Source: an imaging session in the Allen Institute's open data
# What inhibitory neurons in visual cortex do when a mouse quits its task

Seven minutes into an hour-long visual task, a trained mouse stopped working. The pictures kept flashing, and the mouse sat, fidgeted and let them pass. Its inhibitory neurons in primary visual cortex marked the moment: their small response to the onset of a repeated picture stepped up once the picture no longer guided behaviour. At the same time a small, mostly superficial group of cells turned down. That group returned later in the hour, during long spells of stillness. For these cells, work resembled long rest more than it resembled restlessness.

## The circuit and the experiment

Inhibitory neurons control when, and how strongly, the excitatory cells of the cortex answer their inputs. They come in several families. Parvalbumin cells inhibit cell bodies quickly. Somatostatin cells inhibit dendrites and other inhibitory cells. VIP cells mainly inhibit somatostatin cells, and neurogliaform cells, common in layer 1, spread a slow inhibition around them. Here all the families carried the fast calcium indicator jGCaMP8s, with nothing to tell them apart. Every family name attached to a result below is therefore a guess.

The recording followed 536 cell bodies in a six-month-old male mouse, head-fixed on a running wheel, in a column 400 µm wide. They lay at eight depths from 33 to 324 µm, roughly from layer 1 to the bottom of layer 2/3, and each was sampled 9.5 times a second. Activity is given as a percentage change in a cell's fluorescence, relative to its own average or to a stated comparison period.

The mouse was at a late stage of training in change detection. One of eight natural pictures flashed for 250 ms every 750 ms, and a lick just after the picture changed earned water. No flashes were omitted. Five minutes of grey screen came before and after the task, and a 30-second film, shown ten times, ended the session.

For 7.2 minutes the mouse worked impulsively but competently. After five free rewards it caught 12 of 14 changes, while licking at 20% of comparable repeats. It then licked only eight more times and missed all 314 remaining changes. These two periods are called working and idle below. The switch was abrupt, and its cause is unknown. Four seconds after its last regular lick the mouse began shoving the wheel, and the typical cell surged by about 40% for ten seconds. No pupil or eye measurements were available, so the wheel is the only outside witness to arousal, and rest means only a still wheel.

## A twitch recruits almost every cell

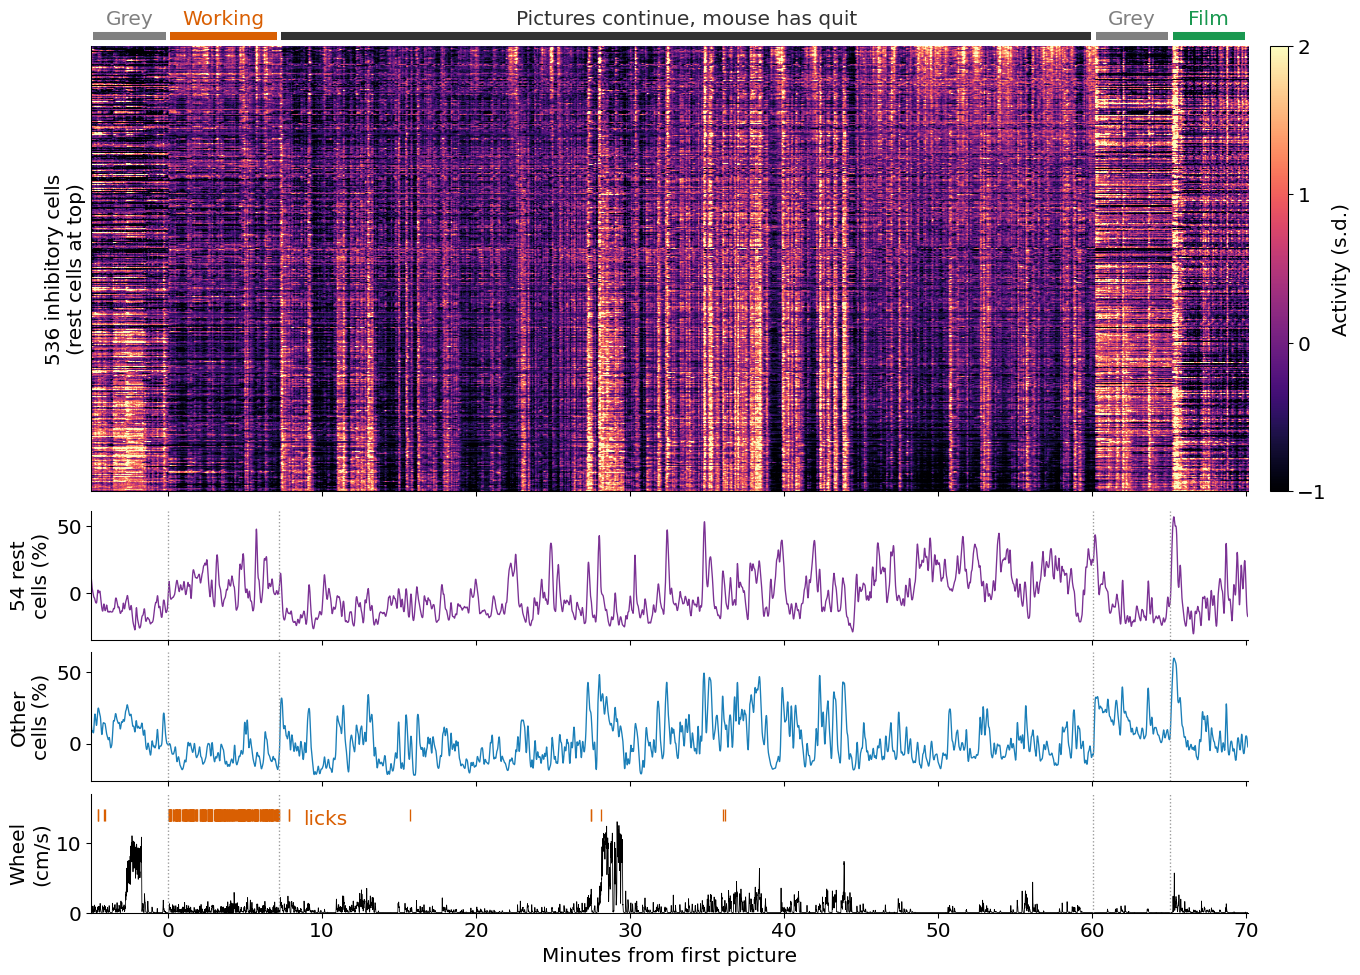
The bright vertical stripes in the session overview are moments when most of the inhibitory population rose together. One shared fluctuation accounted for 40% of the cells' second-to-second variance, and it followed the body. In the idle mouse, 444 cells (83%) tracked wheel movement more closely than chance allows, and only 14 ran against it. On held-out stretches of time, movement predicted 21% of the typical cell's variance from one flash to the next. Picture identity and picture changes predicted 4%.

Very little movement was needed. The mouse ran for only 4% of the idle period, largely in a single bout, and mostly just nudged the wheel. On 128 occasions it stirred after at least five seconds of stillness, typically shifting the wheel 1.3 cm in two seconds. These twitches raised activity in 517 cells and lowered it in five, with a median rise of 17%. The smallest third of them gave 9% and the largest third 20%. The rise was half complete by the time the wheel began to turn. Fidgeting held the typical cell 22% above its still level, and actual running only 28% above.

Movement of the brain under the microscope should brighten some cells and dim others, so it explains such a one-sided result poorly. Nor was the signal just glow from surrounding fibres: with that glow subtracted in full, 88% of cells were still brighter during movement.

Locomotion is known to excite VIP, somatostatin and parvalbumin cells during visual stimulation (Pakan and colleagues, 2016). In this mouse most of that effect arrived with the first few centimetres. The early, quickly saturating rise suggests an arousal or motor-preparation signal, perhaps carried by acetylcholine, more than a measure of speed.

## Quitting strengthens the response to repeated pictures

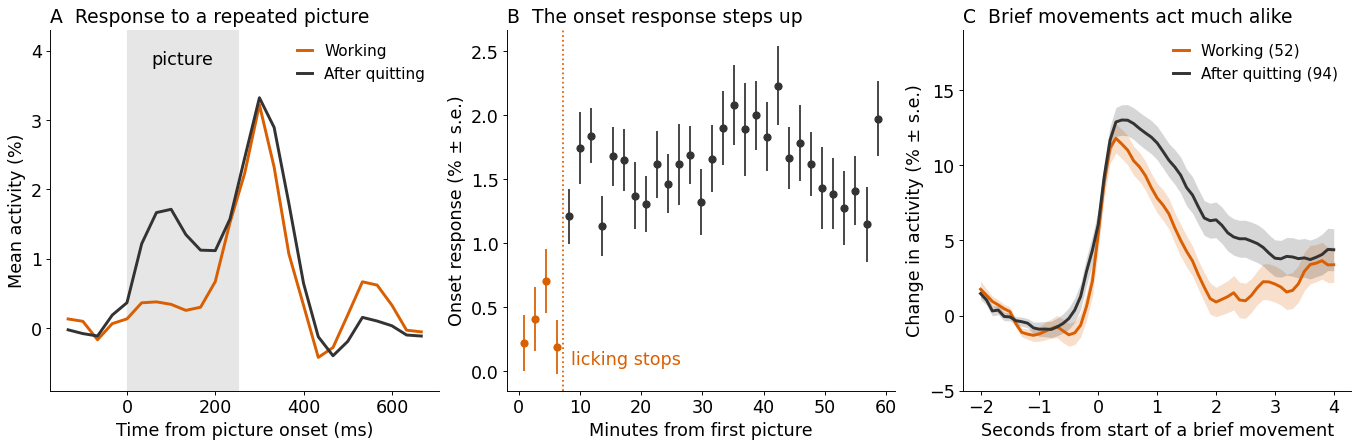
While the mouse worked, the onset of a repeated picture barely moved the population, raising it by 0.4%. After the mouse quit, the same event raised it by 1.6% (panel A). The response was small in any one cell, but it grew in 86% of cells, at every depth, and for all seven pictures that appeared in both periods.

Cells gained a similar amount whether their response had been weak or strong, and the deepest already answered with 1.5% during work. The surrounding fibres stepped up too. With their glow subtracted in full, the cell bodies went from 0.0% to 0.8%, so the direction of the change is firmer than its size.

The growth was a step (panel B). Judged from the neurons alone, the best estimate of its time fell three seconds after regular licking ended, with an uncertainty of up to about a minute either way. No later stretch as long as the working period averaged below 1.3%. Slow drift in the recording would not produce this shape.

Licking did not mask the response, since working flashes with no nearby lick gave only 0.1%. Movement did not create it, since idle flashes gave 1.3% with the wheel still and 2.0% with it moving. The working mouse saw longer runs of the same picture, because its early licks postponed the changes, but the gap remained early in a run (0.6% against 1.6%).

The cells had not simply become less visual during work. Their response to the end of the picture was about the same in the two periods overall, 1.8% and 1.6%, although it halved for the first seven minutes after quitting. Their onset response to a changed picture was also intact, 4.3% during work and 3.8% afterwards. Changes therefore stood out from repeats more sharply in the working mouse, though the working figure rests on only 19 changes.

The mouse also moved differently. During work, 85% of its movements came with licks, typically as one-second jerks, whereas the idle mouse did most of its moving in longer bouts. This probably explains much of why the same wheel speed, about 1 cm/s, lifted the population 12% above stillness during work and 24% afterwards. Brief movements of similar size raised it almost equally, peaking at 12% and 13%, although the rise faded sooner during work (panel C).

One possible mechanism for the step is that a mouse waiting for a change suppresses the predictable input, through feedback to the cortex or thalamus, so that local inhibitory cells receive less drive from repeats. This is a guess. The mouse quit only once, rewards ended with it, and a lasting change in gaze, eyelid or posture at that moment cannot be excluded.

## One cell in ten favours both long rest and work

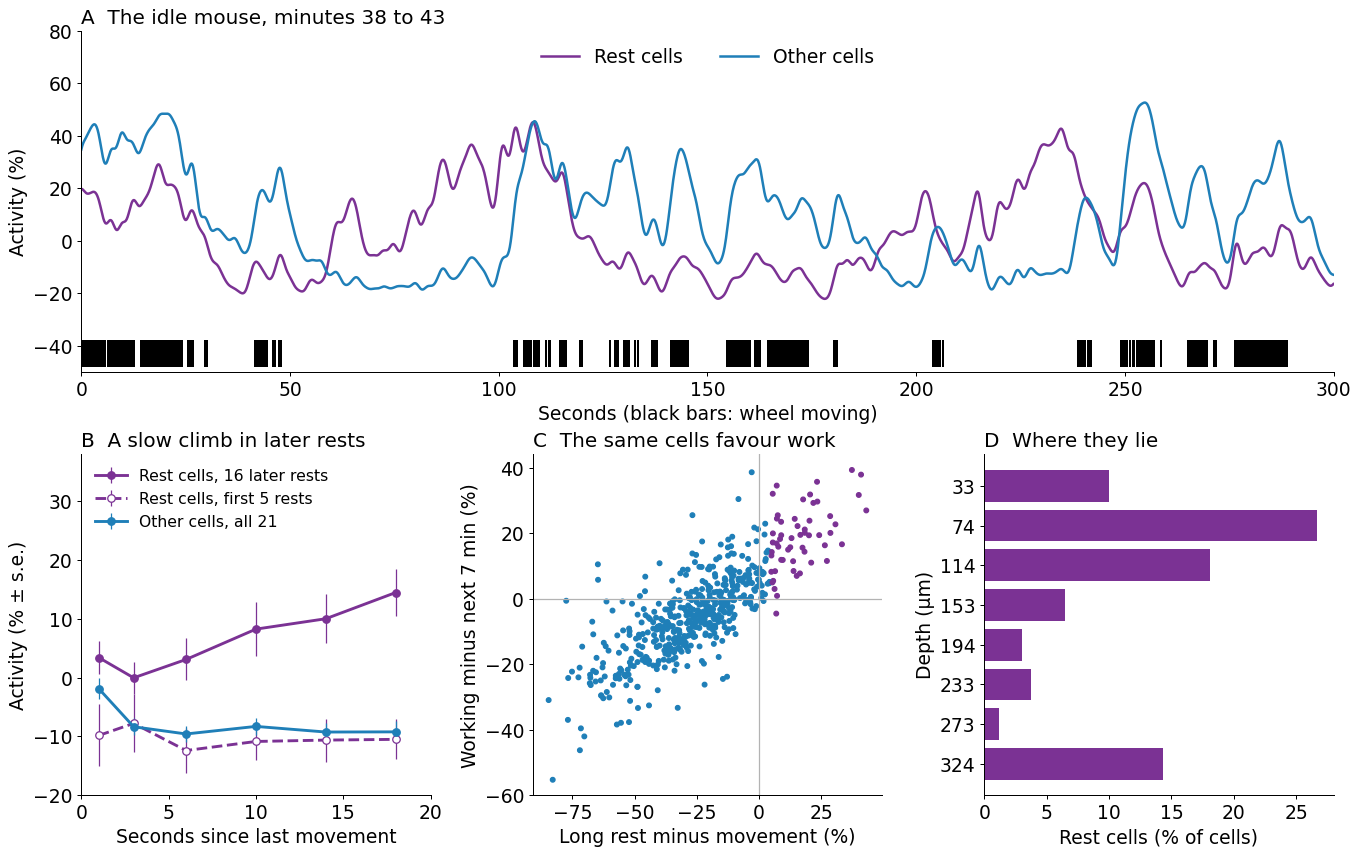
Fifty-four cells, 10% of the population, were at least 5% more active after 16 seconds of stillness than during movement. Call them rest cells. When the wheel stopped, the majority settled within a few seconds and stayed low. The rest cells dipped too, but then began a slow climb (panels A and B). In the 16 rests that lasted over 20 seconds and came after the twentieth minute, they gained about 15% from early to late in the rest.

Stillness alone was not enough. In the first five such rests they gained only 1% on average, and they reached their highest resting levels mostly late in the hour. They seem to follow an internal state that a still wheel only sometimes signals.

They form the tail of a continuum, but a reproducible one. Of 23 cells that met the definition in the first 37 idle minutes, 21 still preferred rest in the last 15. About 40 cells qualified when rests were compared only with movements close to them in time. The nearest neighbours of rest cells typically behaved like the majority, which argues against a local optical cause.

Rest cells were concentrated near the border of layers 1 and 2 (panel D). They made up 21% of cells at 74 and 114 µm, and only 2.5% between 194 and 273 µm. Another eight lay at the deepest level, but six of those qualified only with the help of a slow brightening over the hour.

The surprise is what they did during the task. The working mouse was hardly ever still for eight seconds, yet 53 of the 54 were more active then than in the seven minutes after it quit, by a median of 22%. The other cells were 4% less active. Rest cells dropped within 20 seconds of the last regular lick, and the difference held when only moments of movement were compared. Across all 536 cells, preference for rest over movement predicted preference for work over its aftermath, with a correlation of 0.79 (panel C). Against the whole idle period, long rests included, the rest cells' advantage during work was 8% and the correlation 0.46.

Drowsiness alone does not describe these cells. They rose briefly with twitches, by about 5%, and were even more active in the population's largest surges than in rest. They may also need something on the screen: in long rests facing the closing grey screen they were a third less active than in long rests facing the pictures.

Other work has found inhibitory subtypes that prefer quiet states. They include a putative layer 1 VIP type and some neurogliaform cells, and such subtypes tend to carry more inhibitory acetylcholine receptors (Bugeon and colleagues, 2022). The depth of the rest cells would fit either. A plausible guess is that they receive visual excitation, opposed by a slow suppression that builds during restlessness and takes tens of seconds or longer to wear off. Work, with its brief movements, would then engage that suppression little.

## Each flash produces two beats of activity

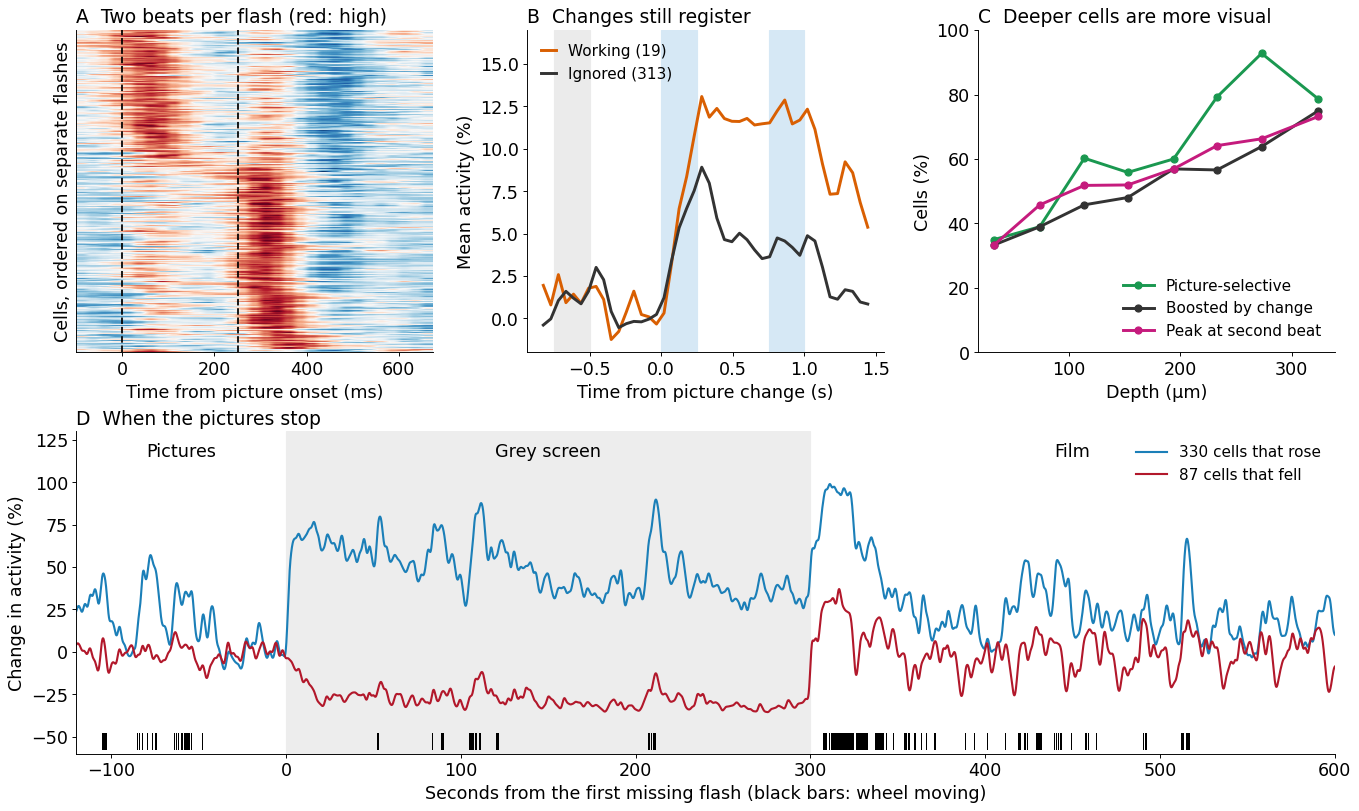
In the idle mouse the population answered each repeated picture twice, about 60 ms after it appeared and about 60 ms after it vanished (panel A). These absolute times are uncertain by a few tens of milliseconds, but the 250 ms between them is secure. Onset produced a reliable rise in 59% of cells and offset in 61%, or 36% and 51% with the surrounding glow subtracted in full.

The cells did not tile the interval in a sequence. Of the 536, 226 peaked on the first beat, 297 on the second and only 13 at any other time. Timing was a lasting trait, with 82% of cells keeping their beat between the two halves of the idle period. Many first-beat cells were already climbing before the picture arrived, and fell while it was still on. VIP cells are known to ramp up between familiar pictures in this task and to be suppressed by them (Garrett and colleagues, 2020), so they probably make up part of this group. Fast cells driven by both edges of the flash, such as parvalbumin cells, are likely contributors to the second beat.

After the second beat the population fell to a trough near 450 ms and rebounded near 550 ms, with nothing happening on the screen. The rebound measured 1.0% in long rests and 0.8% during work, and was absent when the idle mouse moved. Here too, work resembled rest. Familiar stimuli are known to evoke oscillations near 5 Hz in mouse visual cortex (Gao and colleagues, 2021), and the rebound may be one cycle of such ringing. Because every flash lasted 250 ms, the second beat could itself be partly an echo of the first.

## Ignored changes still register

A change of picture that the mouse ignored raised the population by 6.9% over the whole flash, against 2.0% for the preceding repeat (panel B). Changes reliably boosted 280 cells (52%) and reliably reduced none. The boost survived in the 153 changes around which the wheel never moved, at 5.7% against 1.5%.

It did not fade through 53 unrewarded minutes, measuring 6.1%, 7.5% and 7.1% in successive thirds. Within a run of one picture, however, it was gone by the third showing. During work the response was larger, 10.3%, and lasted longer, but licking and reward contribute to that figure.

The mouse's failures thus did not come from a lack of change signals in this part of the cortex. The simplest mechanism is adaptation of the excitatory inputs that carry the repeated picture. A new picture would arrive through fresh synapses, and the inhibitory cells would report the extra drive whether or not the animal cares.

## Deeper cells know more about the picture, and keep their preferences

Responses differed reliably among the eight pictures in 339 cells (63%). That share rose from 37% at the two shallowest depths to 87% at the two deepest (panel C), although measurement noise was similar throughout. The share boosted by changes rose likewise, from 36% to 68%, and the share peaking on the second beat from 39% to 69%.

Selectivity was mostly modest and partly shared. Picture identity explained only about 1.5% of the typical selective cell's variance on single repeats. Even with responses averaged over each run of repeats, it explained more than 30% in only 45 cells. Of the 339, 148 preferred the same picture, a bias that the surrounding glow shared and somewhat inflated. Even so, the population identified the picture on 68% of single held-out flashes, where chance is 12.5%. It reached 93% on changes, 78% during movement and 61% in long rests.

Preferences held fairly well through the hour. The typical selective cell's profile across pictures correlated at 0.76 between the first and second halves, against 0.83 between interleaved samples, which leaves room for only slight drift. The favourite picture stayed the same in 52% of selective cells and in 76% of the 45 most selective.

The gradient probably follows the wiring. Deeper inhibitory cells sit closer to the input from layer 4 and pool the activity of nearby excitatory cells, which would give them a common bias. Superficial cells receive more long-range and modulatory input.

## When the pictures stop, most cells surge and then slowly subside

In the first 45 seconds after the flashes ended, the typical cell's activity rose by 36% (panel D). Running had raised it 29% above the same quiet baseline. In all, 330 cells rose by more than a fifth, reaching half their rise 1.2 seconds after the first missing flash was due. The wheel was still from 48 seconds before this moment until 52 seconds after it. In the few comparably still stretches of the task, the typical cell never rose by more than about 6%.

First-beat cells rose by 55% and second-beat cells by 18%. The effect then waned. By the fifth minute the typical cell was only 13% above baseline, although the cells that had risen were still 32% above. Meanwhile 87 cells fell by more than a tenth. These were the more visual ones: 24% of them were strongly picture-selective, against 5% of the remainder. The film later reversed the pattern. After an initial surge in both groups, the cells that had fallen rose 40% above their late grey level, while 51 of the 60 shallowest cells dropped below theirs.

The flashes ended only once, and arousal without movement may account for much of the jump. But it is unlikely to be the whole explanation. The cells that preferred the closing grey screen had also preferred the opening one, an hour earlier (correlation 0.72). The typical preference was smaller then, 9% against 16%, and was absent while the mouse moved.

In a still mouse, the stream of pictures therefore seems to hold part of the inhibitory population down. Known wiring offers a route. VIP cells in visual cortex prefer weak stimuli and have contrast tuning complementary to that of somatostatin cells (Millman and colleagues, 2020). In auditory cortex, stimulus-driven somatostatin cells suppress layer 1 inhibitory cells (Abs and colleagues, 2018). The 87 cells that fell could include such suppressors. Against this reading, as a group they took about seven seconds to complete half their fall, much slower than the rise they would have to explain.

## What this session suggests

In this one mouse, the inhibitory cells of upper visual cortex carried a small, fast and stable signal about the picture, on top of much larger shifts set by the animal's state and by whether there was anything to see. Those shifts did not simply follow how much the mouse moved. Fidgeting and the end of the pictures raised the majority. Work and the later long rests both kept the majority low and favoured a superficial minority. The two states were not the same, since repeated pictures evoked the full onset response in long rests and little during work. Whether their partial likeness holds in other mice, and which cell family the minority belongs to, remain open.

